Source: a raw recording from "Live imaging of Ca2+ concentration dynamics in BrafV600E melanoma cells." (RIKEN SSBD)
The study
The authors ask what triggers Ca2+ transients in mouse tumour cells, used as a proxy for prostaglandin E2 secretion. The collection includes intravital tumour movies, whole-mouse bioluminescence and recordings of cultured parental or Tbxa2r-knockout (no thromboxane A2 receptor) melanoma cells.

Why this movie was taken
It is one of a series made in sequence in each of six dishes as medium, then thromboxane receptor agonists, were added. Here, serum-starved parental BrafV600E mouse melanoma cells expressing GCaMP6s received nominally 500 nM I-BOP, a thromboxane A2 receptor agonist. The dose is doubtful (the next recording is named "500nM true"); the time of addition is not recorded (inferred: around the start). Inferred earlier steps in this dish: medium (13 min before), 10 nM (9 min) and 100 nM I-BOP (5 min); no washout recorded. Wide-field, 40x. Left: GCaMP6s in grey, brighter when cytosolic Ca2+ rises, gamma 0.7. Right: dF/F of the same field, black (0) through red and yellow to white (1 or more); F is each pixel's 20th percentile over the movie, background included, and field-wide changes were subtracted. Movement and focus shifts also appear in dF/F; a rise lasting the whole movie does not. Nineteen frames, about 10 s apart (4 s exposure), 0 to 180 s; 0.568 µm per pixel, binned and lightly smoothed.

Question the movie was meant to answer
Does cytosolic Ca2+ change in parental melanoma cells during this I-BOP recording, and if so in which cells and when?

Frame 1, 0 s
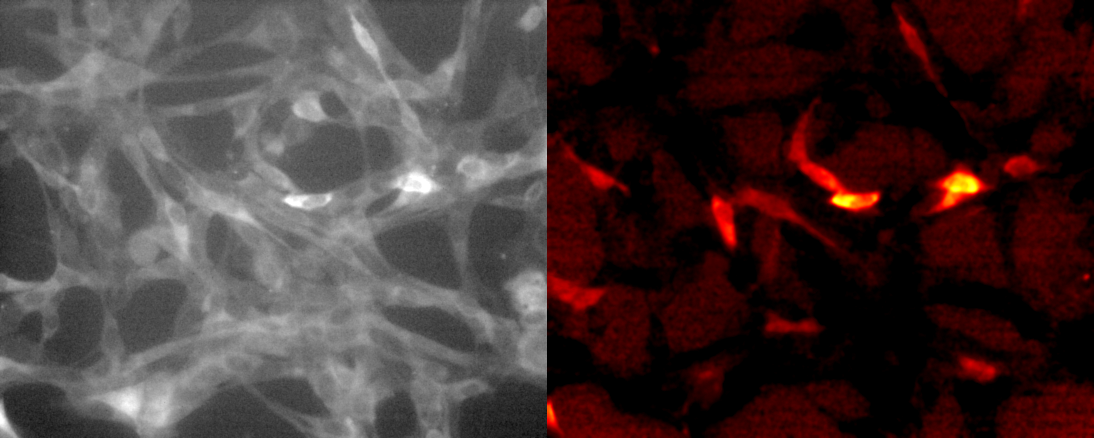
These BrafV600E melanoma cells form a network of overlapping spindle-shaped bodies and long processes around cell-free gaps, and each cell reports its own cytosolic Ca2+ through GCaMP6s. In other cells, the thromboxane A2 receptor couples mainly through Gq to phospholipase C. The resulting IP3 releases Ca2+ from the endoplasmic reticulum, store-operated entry can prolong the rise, and pumps then clear it. Raised Ca2+ can activate cytosolic phospholipase A2, which frees arachidonic acid for prostaglandin E2 synthesis, hence its use here as a proxy. I-BOP tests whether this receptor can start that sequence.

The population is already uneven: about eleven scattered cells have raised Ca2+ while most sit near their own baseline. The strongest are a compact cell on the lower edge of the central gap and another to its right; an elongated neighbour along the gap and several separate cells are moderately raised. Because dF/F is measured against each cell's dimmer frames, these cells must be lower at other times. Some cells bright in GCaMP6s show little dF/F, so their brightness may reflect more sensor, thickness or sustained Ca2+. This many active cells at once is unusual for this population: before any addition, the same area never had more than one clearly raised cell per frame. That makes ordinary spontaneous firing a weaker explanation than a response to the addition, through I-BOP or through fluid handling. The addition time is unknown and earlier doses may remain, so neither cause is established.

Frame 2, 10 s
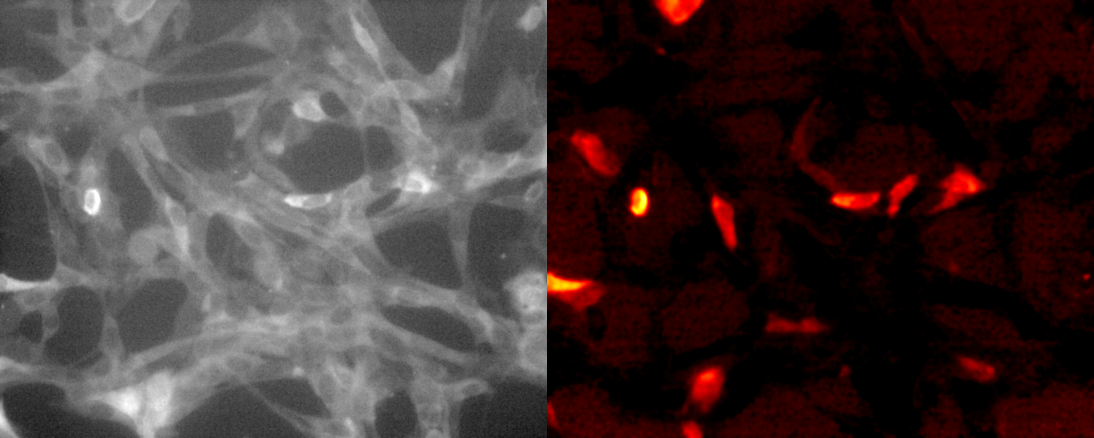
Individual melanoma cells are starting and ending Ca2+ rises on their own schedules, so the active set has changed within one 10 s interval. A compact oval cell left of centre went from baseline to the strongest dF/F in the field. Its GCaMP6s signal forms a bright rim, probably cytosol around a sensor-poor nucleus. Cells at the top edge and lower left also rose, and the left-edge cell climbed further.

Meanwhile the two strongest cells beside the central gap fell partway, and the elongated cells along the gap and at upper right dropped close to baseline, as expected if pumps outpace release and entry. A few others barely changed, suggesting slower or sustained rises.

A small cell between the two declining ones has now risen, which could be local signalling or coincidence. The other new risers are scattered, which argues against a single spreading wave. Asynchronous firing fits either spontaneous activity or uneven receptor responses; these frames cannot separate them.

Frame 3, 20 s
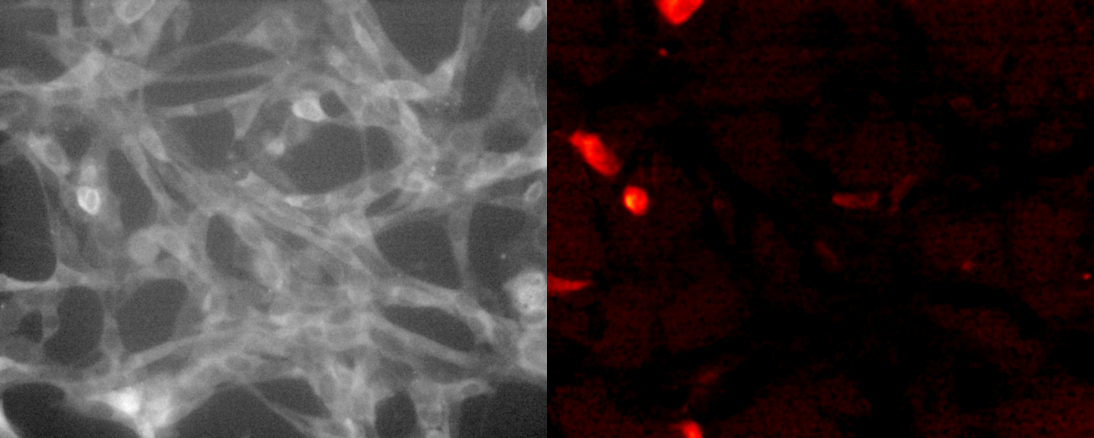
Ca2+ clearance now outweighs new release: most active cells have returned toward baseline within 10 s, and almost none have replaced them. The cell right of the central gap has lost nearly all its dF/F, while the gap-edge cell and its small neighbour keep only a weak remnant. Their GCaMP6s brightness falls too while nearby cells keep their outlines, so a focus shift is an unlikely cause. SERCA and plasma-membrane pumps are probably removing Ca2+ as release stops, and sensor unbinding may slow the visible decay.

A few cells hold on: those at the top edge, upper left and bottom edge remain raised, perhaps through continued entry or slower clearance. The oval cell has dimmed along its right-hand rim, but a crescent pressed against its left side has newly brightened, so Ca2+ is rising there as the oval cell's own rise fades. The crescent may be the end of a neighbouring process, because it lit up as one piece with that process at the start of the 100 nM recording. It could also be the far side of the same cell. Either way, Ca2+ rose in touching regions one after the other.

So many falls together make activity look less independent than I suggested at 10 s. This could be the tail of a loosely shared burst, possibly triggered by addition, or chance. No sustained, population-wide I-BOP response is evident.

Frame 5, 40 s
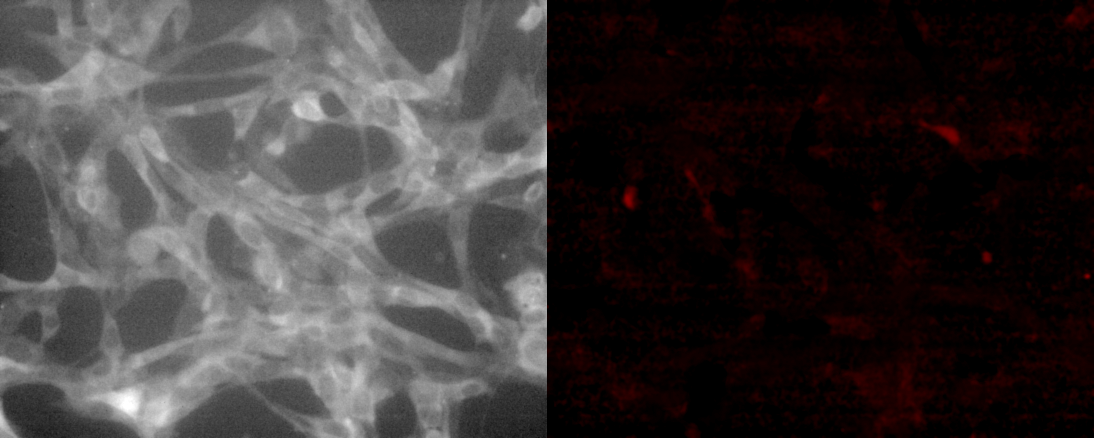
The melanoma population has gone almost quiet as the remaining transients end and only one clear new one appears. Cells at the top edge, upper left and left edge returned to baseline by 30 s, and the bottom-edge cell followed by 40 s. The top-edge cell rose at 10 s, so its rise lasted less than about 30 s, and the continued entry I suggested at 20 s is not needed. Brief release from stores followed by pumping would suffice.

The oval cell's own rim is almost back to baseline by 30 s, so its rise lasted about 20 s. The crescent on its left stays high at 30 s and is clearing by 40 s, a separate and later rise of similar length. A tapered cell at the upper right of the central gap rose by 30 s and was already fading by 40 s, without recruiting obvious neighbours. What appears to be the same cell also fired before any addition, so this rise does not need I-BOP.

About eighteen cells rose within the first 20 s and almost none since, which favours a loose early burst over steady random firing; the pre-addition recording had only two clear rises in three minutes. If I-BOP set off the burst, it is not sustaining it. Receptor desensitisation is one possible reason: in HEK cells, human thromboxane receptors desensitise strongly after agonist, I-BOP included (PMC2680961).

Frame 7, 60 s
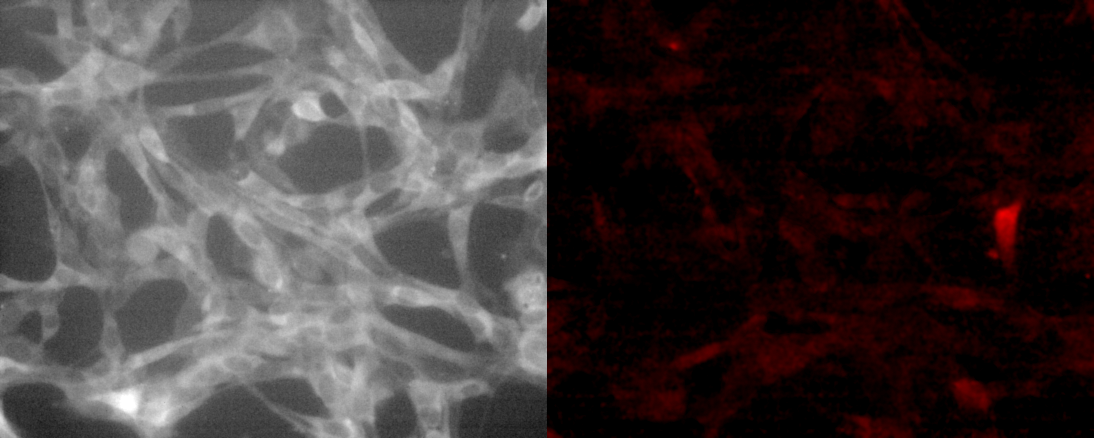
Ca2+ signalling is restarting in a few separate melanoma cells, at a low rate. The clearest is the cell bridging the gap at the right: it rose by 50 s and climbed further by 60 s, strongest at its broad upper end and weaker along its tapering lower part. This climb over at least two frames is slower than the oval cell's jump, suggesting release or entry that keeps outpacing the pumps. A cell near the lower right corner and an elongated one at lower left also climb, more weakly, while a bottom-edge cell peaks at 50 s and then fades. The oval and tapered cells are back at baseline.

Faint dF/F now also follows much of the cell network but not the gaps. It appears as the GCaMP6s image of cells and gaps together becomes about a quarter brighter than at 0 s, a change that dF/F only partly removes. A lamp, focus or fluid-level change would brighten both. A modest Ca2+ rise shared by all cells is not excluded, since blurred cell light also reaches the gaps, but recordings without agonist drift by about 13 to 19%.

One strong transient at a time resembles this population's activity before any addition. It therefore looks like background firing after the early burst, rather than a continuation of it.

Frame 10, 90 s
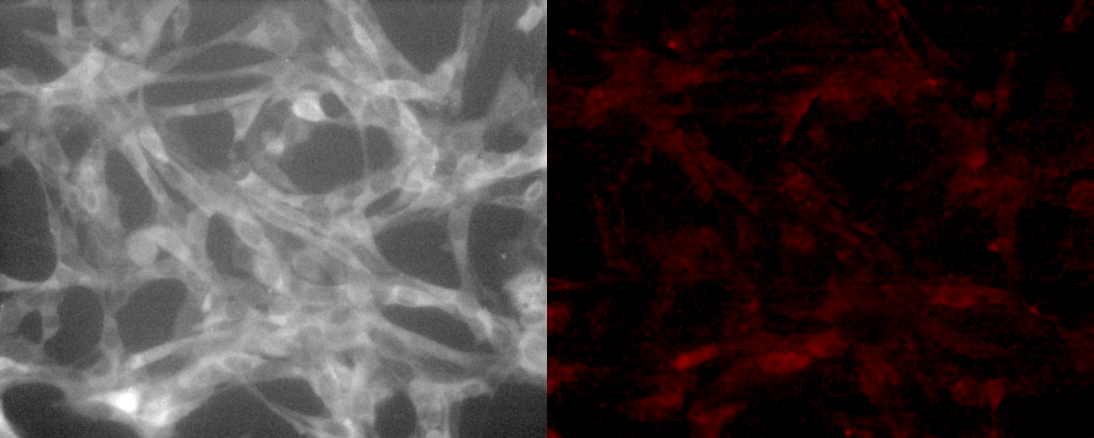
The melanoma cells have shifted from a strong isolated transient to weak, slow Ca2+ rises. The gap-bridging cell lost about half of its dF/F by 70 s and was close to the surrounding level by 80 s, so its rise lasted about 30 s. Pumps caught up sooner than my 60 s reading of sustained release or entry implied. The cell near the lower right corner also faded over 70 to 80 s.

Below the central network, adjoining cells rose modestly over 70 to 80 s and remain raised at 90 s, while the lower-left elongated cell strengthens at one end. An elongated cell along the lower-right gap also rose by 70 s and stays weakly raised. Low-level store release balanced by pumping, or modest Ca2+ entry, could produce such plateaus. Adjacent cells might share a signal, but overlap and movement could also link them.

Faint dF/F across the cell network has levelled off, rising and falling slightly with the brightness of the whole field, gaps included. That points to residual field-wide drift more than to Ca2+, although a weak shared receptor response cannot be excluded. No strong response to I-BOP appears across the population.

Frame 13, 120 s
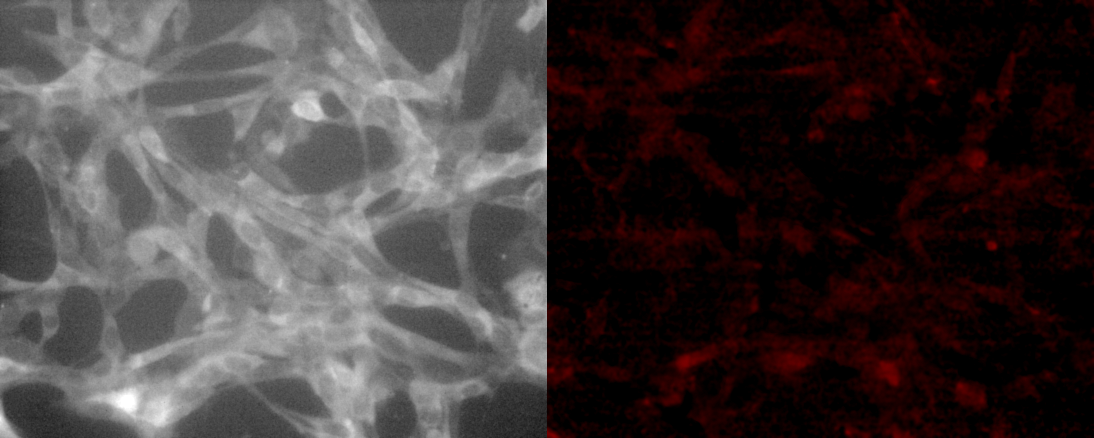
The melanoma population stays in a low-activity state, with weak Ca2+ rises moving between a few cells and no strong transient starting. The adjoining cells below the central network have lost part of their rise since 90 s, and the elongated cell along the lower-right gap faded by 100 s. Clearance therefore seems to be slowly overtaking whatever supplied those plateaus. Two compact cells nearer the bottom edge became more distinct by 110 s and held to 120 s, as did a spot right of the central gap and the curved process below it. Small store release or entry nearly matched by pumping could explain these, but the GCaMP6s images barely change, so slight movement remains possible.

The faint network-wide dF/F dipped at 100 s, returned at 110 s and weakened again. This flicker makes the shared receptor response I considered less likely than focus or correction error. Two minutes in, no coordinated I-BOP response is evident.

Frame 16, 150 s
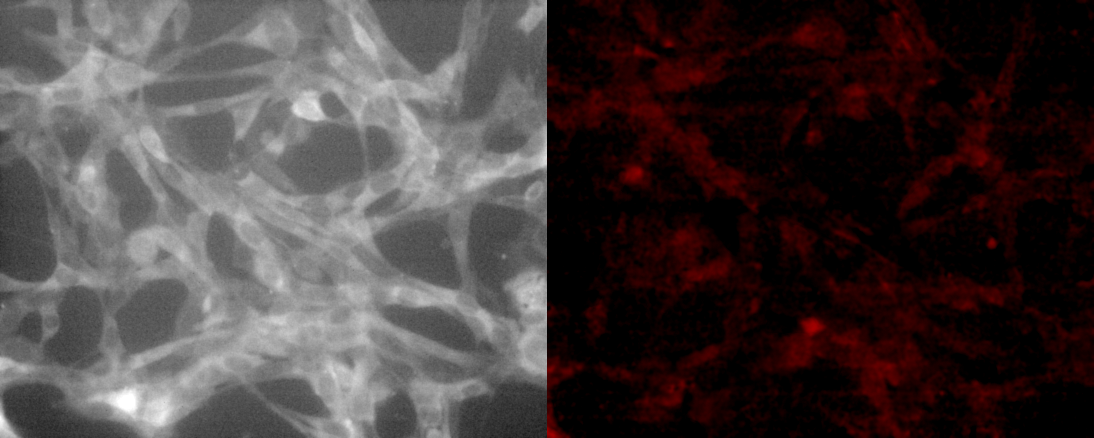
Discrete Ca2+ transients have resumed in a few melanoma cells, while most of the population stays near baseline. A small compact cell left of centre, just above the oval cell, rose by 130 s, peaked at 140 s and was clearing by 150 s. Its GCaMP6s brightened visibly at the peak while its neighbours kept their outlines, so a real rise is more likely than a focus shift. Brief store release followed by pumping would explain this time course. The same cell had also fired about four minutes earlier, at the end of the 100 nM recording, so it fires repeatedly.

At the lower centre, a spot in the crowded cells brightened at 140 s and then faded, while a small region beside it rose by 150 s. That second region was also raised at 0 to 10 s, so it has fired before in this recording. A local signal could have passed from the spot, but two independent rises are equally possible.

Earlier weak rises are ending: the compact cell near the lower right faded by 140 s, and the lower-left elongated cell lost about half its excess between 130 and 140 s. A rounded cell near the top and another below the oval cell show faint gains, within reach of movement or focus error. This scattered turnover still looks asynchronous and gives no sign of a shared I-BOP response.

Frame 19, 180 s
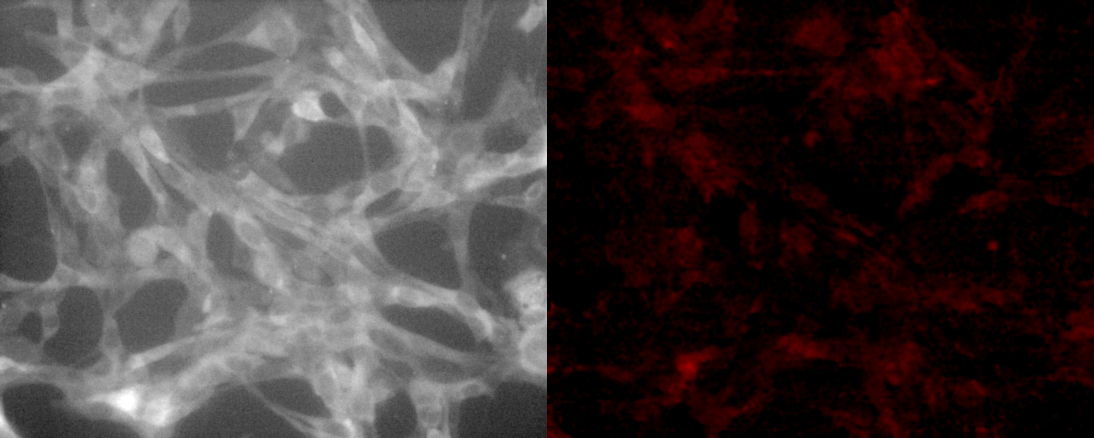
The melanoma cells end the recording near baseline, with Ca2+ clearance finishing the last transients and one modest rise returning. The small compact cell left of centre was back at baseline by 160 s, so its rise lasted roughly 30 s. The small lower-centre region lost most of its dF/F by 160 s and the rest by 170 s. Store release followed by pumping fits both.

The end of the lower-left elongated cell, which held a weak plateau until about 130 s, rose again by 170 s together with a short adjoining segment and held to 180 s. Weak release or entry that comes and goes could produce this, but slight movement where cells overlap could contribute. Fainter patches, including cells to the upper right of the central gap, remain within focus or correction error.

Over three minutes, Ca2+ did change, but in scattered cells: many in the first 20 s, then few and mostly weaker. The later events match the low rate seen in these cells before any addition. The early cluster exceeds that rate, so a brief response to the addition is the better reading, though I-BOP cannot be separated from fluid handling without a vehicle step in this dish. A rise sustained throughout, or shared by all cells, would be largely hidden in dF/F.

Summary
Each melanoma cell sets its cytosolic Ca2+ by balancing release and entry against pumping, and GCaMP6s reports the result. In other cells, thromboxane receptors act through Gq, phospholipase C and IP3 to release stored Ca2+; this movie shows none of those steps directly.

About eleven scattered cells were active at the start, most strongly two beside the central gap (0 s). By 10 s these were falling while an oval cell left of centre and others rose, giving about eighteen risers in all; by 20 s most had dimmed. As the oval cell faded, a crescent touching its left side rose and stayed high to 30 s. A near-quiet period followed around 40 s. The gap-bridging cell then rose at 50 to 60 s and was near baseline by 80 s. Weak, slow rises dominated from 70 to 120 s, and brief transients appeared at 130 to 150 s. The cells ended near baseline, with the lower-left elongated cell weakly raised again. The clearer transients lasted roughly 10 to 30 s, which fits brief store release followed by pumping, although entry was not tested.

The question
Partly. Ca2+ clearly changed in scattered cells: a cluster of about eighteen in the first 20 s, including the central-gap pair and the oval cell, then mainly single cells such as the gap-bridging cell (50 to 70 s) and the small compact cell (130 to 150 s). Most cells showed no distinct transient, and no synchronous response appeared.

The same area before any addition had at most one clearly raised cell per frame and two clear rises in three minutes. It had three raised cells at the start of the 100 nM recording and ten separate active areas here. The early cluster therefore exceeds baseline, as a brief response to the addition would, while later firing does not. I-BOP is still not proven as the cause. One medium-only recording in another dish also began with two active cells, adding fluid can release ATP from cultured cells (PMC5610203), and the addition time and dose are uncertain. It is also one dish dosed in sequence, where earlier doses may have sensitised or desensitised cells.

The faint network-wide dF/F is unreliable. The whole GCaMP6s image, gaps included, brightened by about a quarter over the first 60 to 70 s, and the faint signal follows that brightness. Recordings without agonist drift by 13 to 19%. A modest Ca2+ rise shared by all cells, or one lasting throughout, would be largely hidden.

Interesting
1. Compact or rounded cells produced several of the strongest transients (0, 10 to 20, 140 s). They could be detaching, dividing or stressed cells with different Ca2+ handling. Low confidence: thin cells may simply give weaker signals. Segment all cells, relate event rate to shape, and add cell-cycle and viability markers.

2. Neighbours sometimes rose in sequence: the oval cell at 10 s and the crescent touching it at 20 s, and a small cell between the two central-gap cells by 10 s. Local ATP, prostanoid or gap-junction signalling is possible. The order is clear for the oval cell and crescent, but whether these are two cells, and the cause, are not. Image faster, compare with shuffled positions, and block each route.

3. Some cells fire repeatedly. The small compact cell fired at the end of the 100 nM recording and again here, the elongated cell along the central gap was active early in both, and the tapered cell appears to have fired before any addition. A fixed excitable subset is plausible, at moderate confidence. Track single cells through every dose, with a vehicle step and a receptor antagonist.

